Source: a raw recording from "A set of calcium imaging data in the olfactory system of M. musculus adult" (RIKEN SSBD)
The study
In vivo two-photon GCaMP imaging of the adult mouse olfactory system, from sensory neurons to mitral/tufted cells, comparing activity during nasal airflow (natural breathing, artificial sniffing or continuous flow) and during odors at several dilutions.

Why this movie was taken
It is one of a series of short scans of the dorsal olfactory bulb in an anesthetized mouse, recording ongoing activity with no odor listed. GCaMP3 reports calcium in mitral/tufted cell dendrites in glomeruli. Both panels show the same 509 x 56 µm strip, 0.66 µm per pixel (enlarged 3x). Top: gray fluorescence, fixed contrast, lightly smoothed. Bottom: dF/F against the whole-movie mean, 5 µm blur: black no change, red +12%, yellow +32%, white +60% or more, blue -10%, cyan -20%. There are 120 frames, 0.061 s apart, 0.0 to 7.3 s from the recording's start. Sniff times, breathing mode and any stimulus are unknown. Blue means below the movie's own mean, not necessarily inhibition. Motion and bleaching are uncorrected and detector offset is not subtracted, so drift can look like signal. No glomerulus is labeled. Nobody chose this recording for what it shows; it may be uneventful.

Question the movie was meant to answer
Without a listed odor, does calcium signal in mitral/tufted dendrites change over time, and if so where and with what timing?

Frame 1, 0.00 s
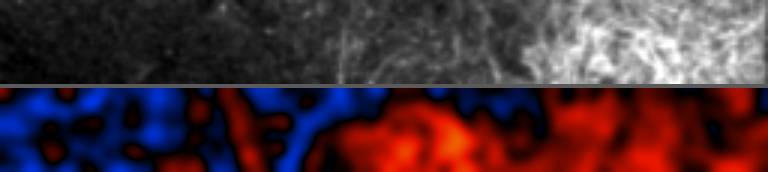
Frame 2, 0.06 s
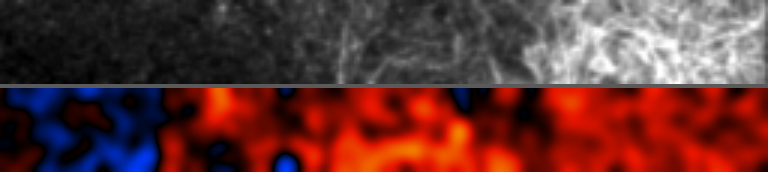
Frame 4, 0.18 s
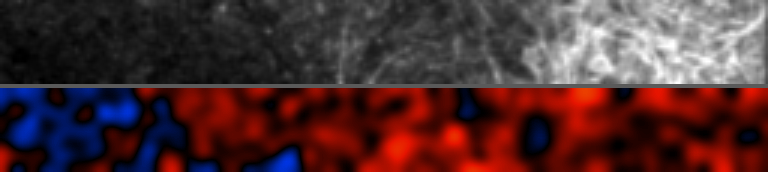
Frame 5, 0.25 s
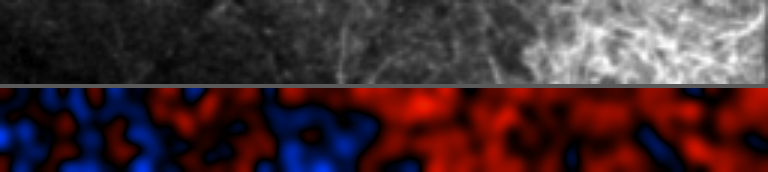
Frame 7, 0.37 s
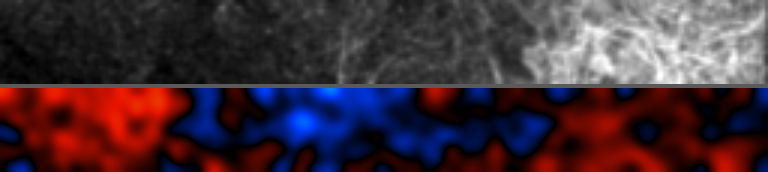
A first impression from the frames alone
A breathing-rate rhythm stops at a glomerulus-like edge. Seen: the margin swings about 10-17% from trough to peak every 0.37 s for the whole movie. The core next to it can stay nearly flat and low through full cycles (3.8-4.1 and 6.8-7.2 s). The edge keeps its place along the curved fibers at 1.04, 1.47, 1.84, 3.13, 4.17, 5.34 and 6.87 s. Known: sensory neurons can respond to airflow, and bulb activity can follow breathing without odor. Inference: neighboring glomeruli receive or express airflow drive very differently. Depth movement is the main alternative, because the straight fiber itself is often the deepest point of a trough (4.36, 4.78, 6.26 s).

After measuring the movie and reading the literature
Neighboring smell centers follow the breathing-rate rhythm unequally
In one anesthetized mouse recording with no listed odor, a patch of nerve-cell branches in the smell center brightens and dims about 2.7 times a second, probably with each breath, while the patch beside it does so about four times more weakly across a sharp border, which fits what is already known about differences between such patches.

First, what cannot be tested here: there is no breathing trace, calcium-insensitive reference, nostril block or odor map. Respiration, airflow as the cause and glomerular identity are therefore inferred, and depth movement is not fully excluded.

What is seen is a rhythm on one side of a border. The area around the straight fiber brightens and dims at 2.68 Hz, about 20% from trough to peak, in 19 of 19 scored cycles. Across one diagonal border its amplitude falls from 11.4% to 2.6%; the fall appears in 6 of 6 row bands and is 4-9 µm wide in four. Strong steps are not general: only 2 of 26 adjacent grid pairs in this movie differ more than 3-fold.

'Stops' goes too far. The core keeps a weak rhythm. It is near zero in three of seven windows, but a steady weak rhythm plus the core's own irregular activity would vary as much.

The serious rival is breathing-driven movement. Small lateral movement at the rhythm, 0.05-0.1 µm, is present in all three strips. In this movie every rhythmic block, 25 of 25, moves nearly together, as movement would predict, and the straight fiber is modulated somewhat more than its flanks. These facts count against me. Yet lateral shift explains under 1% of the signal, the fiber keeps its width, and the curved border line 20-40 µm away oscillates only 1.5-2.4% in 5 of 6 rows (4.6% in the sixth) against about 13% for the straight fiber. In the other two strips, 7 of 24 and 5 of 30 rhythmic blocks lie more than 45 degrees from the main phase, mostly stable between halves. One common movement does not readily give that. I put calcium activity differing between patches at about 80%, with movement as a probable minor contributor.

The display steps could blur the border and make the core look low, but could not create the rhythm; a scanned oscillation should shift 59 degrees from top to bottom, and 56 was found in the margin, though 42 in the bright field.

This is known biology. The nearest paper opened measures breathing-locked calcium without odor in sensory terminals and mitral/tufted cells. Another reports, second-hand, that the likely source paper, which I could not open, found airflow-responsive mitral dendrites in 80% of glomeruli. What is left is one clear example of a border. A post-hoc opposition between the dim left field and the core (r = -0.56) rests on about four events and is only a lead.

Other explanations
(1) Axial, possibly tilted or local, movement with breathing as the main cause (about 13%). For: small lateral movement at the rhythm is real, 0.07-0.16 display px (0.05-0.1 µm), above null in essentially all regions of 3 of 3 strips, so some depth movement is likely; in the main movie all rhythmic blocks share one phase (0 of 25 above 45 degrees), as movement predicts; fiber contrast is modulated more than its flanks (15.1% versus 10.4% raw, 11.6% corrected), and fiber height above its surroundings changes from 0.081 to 0.103. Against: lateral shift explains under 1% of the oscillation; structures 20-40 µm apart differ about 3-9 fold; fiber width is constant; other strips have stable intermediate phases. Movement probably contributes a minor part. (2) Laser, detector or scan artefact (under 1%): fixed spatial border and patch-specific phases in other strips. (3) Blood-volume or cardiac shading (about 2%): a heartbeat would have to be near 13.6 Hz to alias to 2.7 Hz. (4) Within the best reading, two views of the core: a weak steady rhythm masked by larger irregular activity (about 75%, favored by the a check control) or true episodic dropout (about 20%; three of seven windows near zero).

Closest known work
Nearest opened: PMC7378796: two-photon GCaMP6f without odor in anesthetized mice; 90.2% or 100% (by test) of OSN glomeruli sniff-locked, and 67.5% of tufted and 17.8% of mitral cells. Same: baseline breathing-locked calcium that varies between units. Different: terminals and cell bodies with a breathing trace, not M/T dendrites on either side of one border. PMC13116878 (opened): glomerulus-specific basal map, partly airflow dependent, in awake mice; different: ratiometric level, not single cycles. PMC6597857 (opened): slow artificial inhalation; 22 of 231 superficial tufted and 0 of 89 mitral cells respond to clean air, a weaker baseline response than seen here. PMC8059884 (opened): glutamate onto M/T dendrites; glomeruli may show strong or no respiratory coupling, but during odor. PMC5179112 (abstract only): mitral-layer activity synchronizes with respiration without odor. PMC8007577 (abstract only): respiration-locked activity attributed mainly to mechanosensitive OSNs. Left as new: only one clear example of a border, and the untested lead in novel_case.

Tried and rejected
Display processing: the dF/F panel matches the gray panel (r rounds to 1.00). The 8-bit, smoothed, 3x-enlarged movie and whole-movie mean could not create the temporal rhythm; they can blur the border, and the mean baseline makes the core look 'low' through slow decline. Gamma 0.8 was inverted by assumption, and background is a guess, so percentages are approximate. One short 509 x 56 µm excerpt may cut glomeruli. Whole-frame registration (steps of 0.05 px) was too coarse and was replaced by local regression. Its gain and offset terms are collinear and not relied on individually. My earlier claim that background fully explains the fiber maximum is withdrawn. Core silence as a separate state: unproven. Phase difference across this border: none found. A 16% amplitude block at the dark lower left corner is near background and ignored.

